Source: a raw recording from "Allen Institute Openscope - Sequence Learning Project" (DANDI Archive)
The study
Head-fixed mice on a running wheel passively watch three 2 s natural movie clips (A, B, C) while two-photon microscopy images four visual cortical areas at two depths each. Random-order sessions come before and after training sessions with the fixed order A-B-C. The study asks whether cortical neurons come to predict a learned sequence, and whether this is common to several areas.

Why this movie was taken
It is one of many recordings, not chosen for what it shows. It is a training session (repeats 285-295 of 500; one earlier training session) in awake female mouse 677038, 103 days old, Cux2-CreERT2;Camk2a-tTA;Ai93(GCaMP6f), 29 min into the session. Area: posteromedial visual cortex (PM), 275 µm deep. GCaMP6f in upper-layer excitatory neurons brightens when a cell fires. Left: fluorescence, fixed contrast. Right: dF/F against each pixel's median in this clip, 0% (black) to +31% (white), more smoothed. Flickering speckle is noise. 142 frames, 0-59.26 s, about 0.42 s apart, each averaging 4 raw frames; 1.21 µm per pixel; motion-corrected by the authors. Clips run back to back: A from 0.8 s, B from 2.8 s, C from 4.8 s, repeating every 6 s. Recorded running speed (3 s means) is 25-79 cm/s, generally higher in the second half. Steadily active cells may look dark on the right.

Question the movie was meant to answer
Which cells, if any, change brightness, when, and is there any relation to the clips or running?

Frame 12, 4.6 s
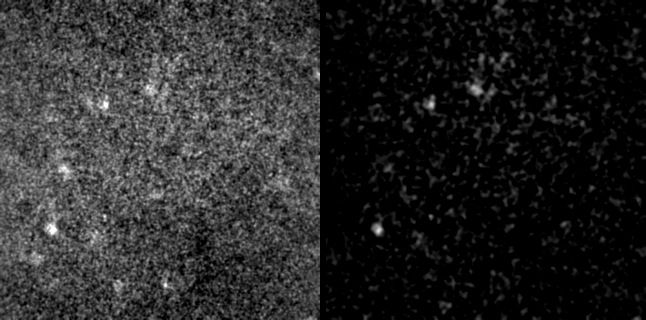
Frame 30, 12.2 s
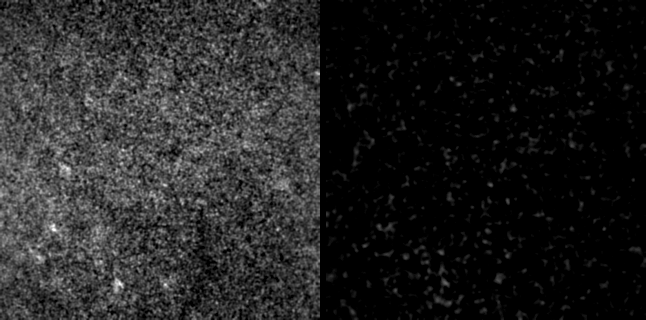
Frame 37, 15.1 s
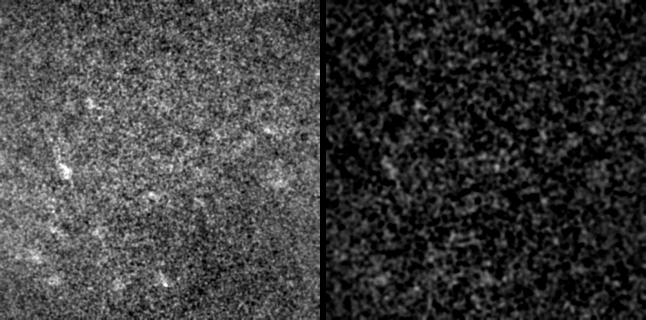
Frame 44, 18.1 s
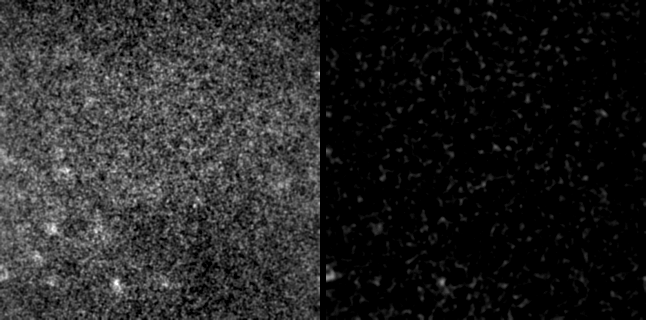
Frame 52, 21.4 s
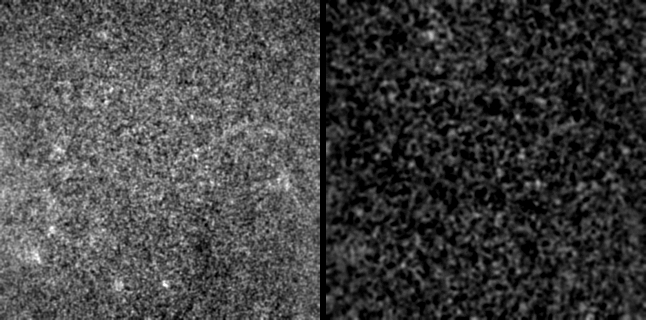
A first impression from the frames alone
A neuron fires at the B-to-C change on five of the first six passes, then skips the last four. Seen: activity at 4.6-5.0, 10.9, 16.8, 22.7 and 34.9 s, each just before or within about 0.2 s of C's start, and none at the changes near 40.8, 46.8, 52.8 and 58.8 s. Known: visual latency and GCaMP6f rise make it unlikely that C's own images started events seen before or at C onset. Inference: a late-B scene or learned anticipation of C drives it, and the response is then lost through adaptation, a state change with faster running, or chance. The soma is hard to see when silent, so a small depth drift of this cell is not excluded.

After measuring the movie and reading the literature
A neuron tuned to clip B's last moments
One brain cell that seemed to anticipate the next film clip more simply marks the end of clip B: before the mouse was taught any clip order it already fired there in 3 of 8 showings, once each before clip A, clip C and a blank screen, and it skipped many passes on other days too.

Untested first: what image late in B drives this cell, and why it falls silent, cannot be settled from three one-minute excerpts; the stimulus frames, pupil and the other repeats are not here.

The first reader noticed a neuron in posteromedial visual cortex that brightened when clip B gave way to C on five of the first six passes, then stopped. The pixels bear this out. After subtraction of surrounding tissue, every frame above 2.5 noise units lies between 0.2 s before and 0.7 s after C's start: 5 of 10 changes, with nothing clear in the last four. Random spots analysed identically do not show it. With 0.42 s frames, a rise before C is visible on two passes only.

The interesting reading was that the trained animal expects C. The same field was imaged in two other clips of this mouse, and 22 co-registered spots, this cell among them, keep their clip preferences across days. In a random-order session with no A-B-C training on record, the cell fired strongly at 3 of 8 B endings: once before A, once before C, once before grey. Shuffled labels give p = 0.006; 0 of 5 C onsets without B drove it. Over the three clips it answered 10 of 27 B endings and 0 of 57 other stimulus endings. Anticipation of C is therefore not needed, although eight showings cannot exclude a small influence of training or of the next clip.

The silence is less certain. The cell skipped most B endings on the earlier days too (2 of 10 and 3 of 8 hits). Five hits all within the first six passes have a probability of 2.4%, computed after the pattern was noticed. In this clip the response falls as running rises, and other cells also quieten, but time and running rise together, one hit came at about 68 cm/s, and neither the day-earlier clip nor the pooled 27 endings shows a relation with running. A slight focus change is not excluded: early and late images differ more than random splits, and the resting brightness fell, yet a full-sized event followed. Choice of minute may also make the gap look special.

Brief movie-locked firing with stable timing and variable gain is established in mouse V1 (PMC8397750), and movie tuning is near universal in AM-PM (PMC10619982). What remains is one clean example in PM, in one mouse. The next test is this cell's late-B response over all 500 repeats and the later random block, against running speed and a focus measure.

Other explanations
Learned anticipation of C as main cause: about 3%; fires before A and grey before training. Training-dependent gain on top of the late-B response: about 10%; not testable with 3/8, 2/10 and 5/10. Response to C's onset: about 2%; 0 of 5 C onsets without B. Different neighbouring cell in the older session: about 5%; see the identity control. For the silence: running or arousal about 30%. For: in the main clip amplitude falls with running (Spearman -0.73, p 0.016), and large events in other cells fall from 113 to 46 between halves (a count helped by one very active cell). Against: repeat number predicts better (-0.95, confounded); one hit came at about 68 cm/s; in the day-earlier clip there is no relation (-0.13, p 0.73), and pooled over 27 endings none (-0.14, p 0.47); hits are 4/11 below 5 cm/s, 5/10 at 5-50, 1/6 above 50, the last all from this clip. Chance clustering about 35%: p 0.024, computed after the pattern was chosen. Adaptation about 10%: already at repeats 285-295. Slight depth or focus change about 20%, not excluded: early-late image correlation 0.933 against 0.953-0.955 for random splits, and the cell's baseline fell 25 units (random-disc sd 4.9). Against it: in-plane shift under 0.04 px and a full-sized event (133 units) after the quiet baseline fell. Processing artefact about 1%: see tried_and_rejected.

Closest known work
Nearest: PMC8397750 (Xia 2021; opened, passages): mouse V1 neurons answer repeated natural movies with brief, stochastic episodes, stable in time and unstable in gain over weeks. Same phenomenon. What is left as new: only one example in PM, with the next clip varied; the minute-scale silence is not established as a phenomenon. PMC10619982 (opened, passages): about 97% of AM-PM units are movie-tuned; spikes, longer movie. PMC8967903 (opened, passages): running often correlates with lower activity in PM, with cells of both signs; possible account of the loss. PMC9481246 (opened, passages): behavioural state explains a significant part of apparent drift between movie repeats. PMC10849505 (opened, passages): V1 sequence training; apparently anticipatory ramping was already present at baseline and unchanged by training; same caution, different stimuli. PMC8397766 (search result only): drift of V1 movie responses over sessions.

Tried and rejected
Could processing produce it? Averaging 4 raw frames blurs onset by 0.42 s but cannot create an event at one cell and not at random discs; the median-based dF/F panel was not used for the trace; display clipping limits amplitudes, not timing; a 59 s excerpt could create the apparent 'loss' by choice of minute, and this is not excluded. Whole-field brightness varies by a few percent with the clips; ring subtraction removes it. Results against or unhelpful: circular-shift test in the main clip gave p 0.05 because whole-cycle shifts preserve locking; one random disc in the random-order clip reached 1.76 against the cell's 1.79, and a grid shows stronger late-B signal near x=72, y=108 (3.43), uncorrelated with the target (r -0.06), so late-B firing is not unique to this cell there; off-time bumps z 2.7 in grey at 18.9 s (random order) and z 2.6 in C at 10.5 s (day earlier); many other cells are clip-locked too. Registration to the older session is weaker (0.77) and 7 of 22 spots have matched r below 0.13 there. Other animals' movies were not opened, as this cell cannot be followed there. Scripts failed partway; missing parts were rerun in checks. Not run because the data are not here: all 500 repeats, the post-training random block, stimulus frames, pupil.

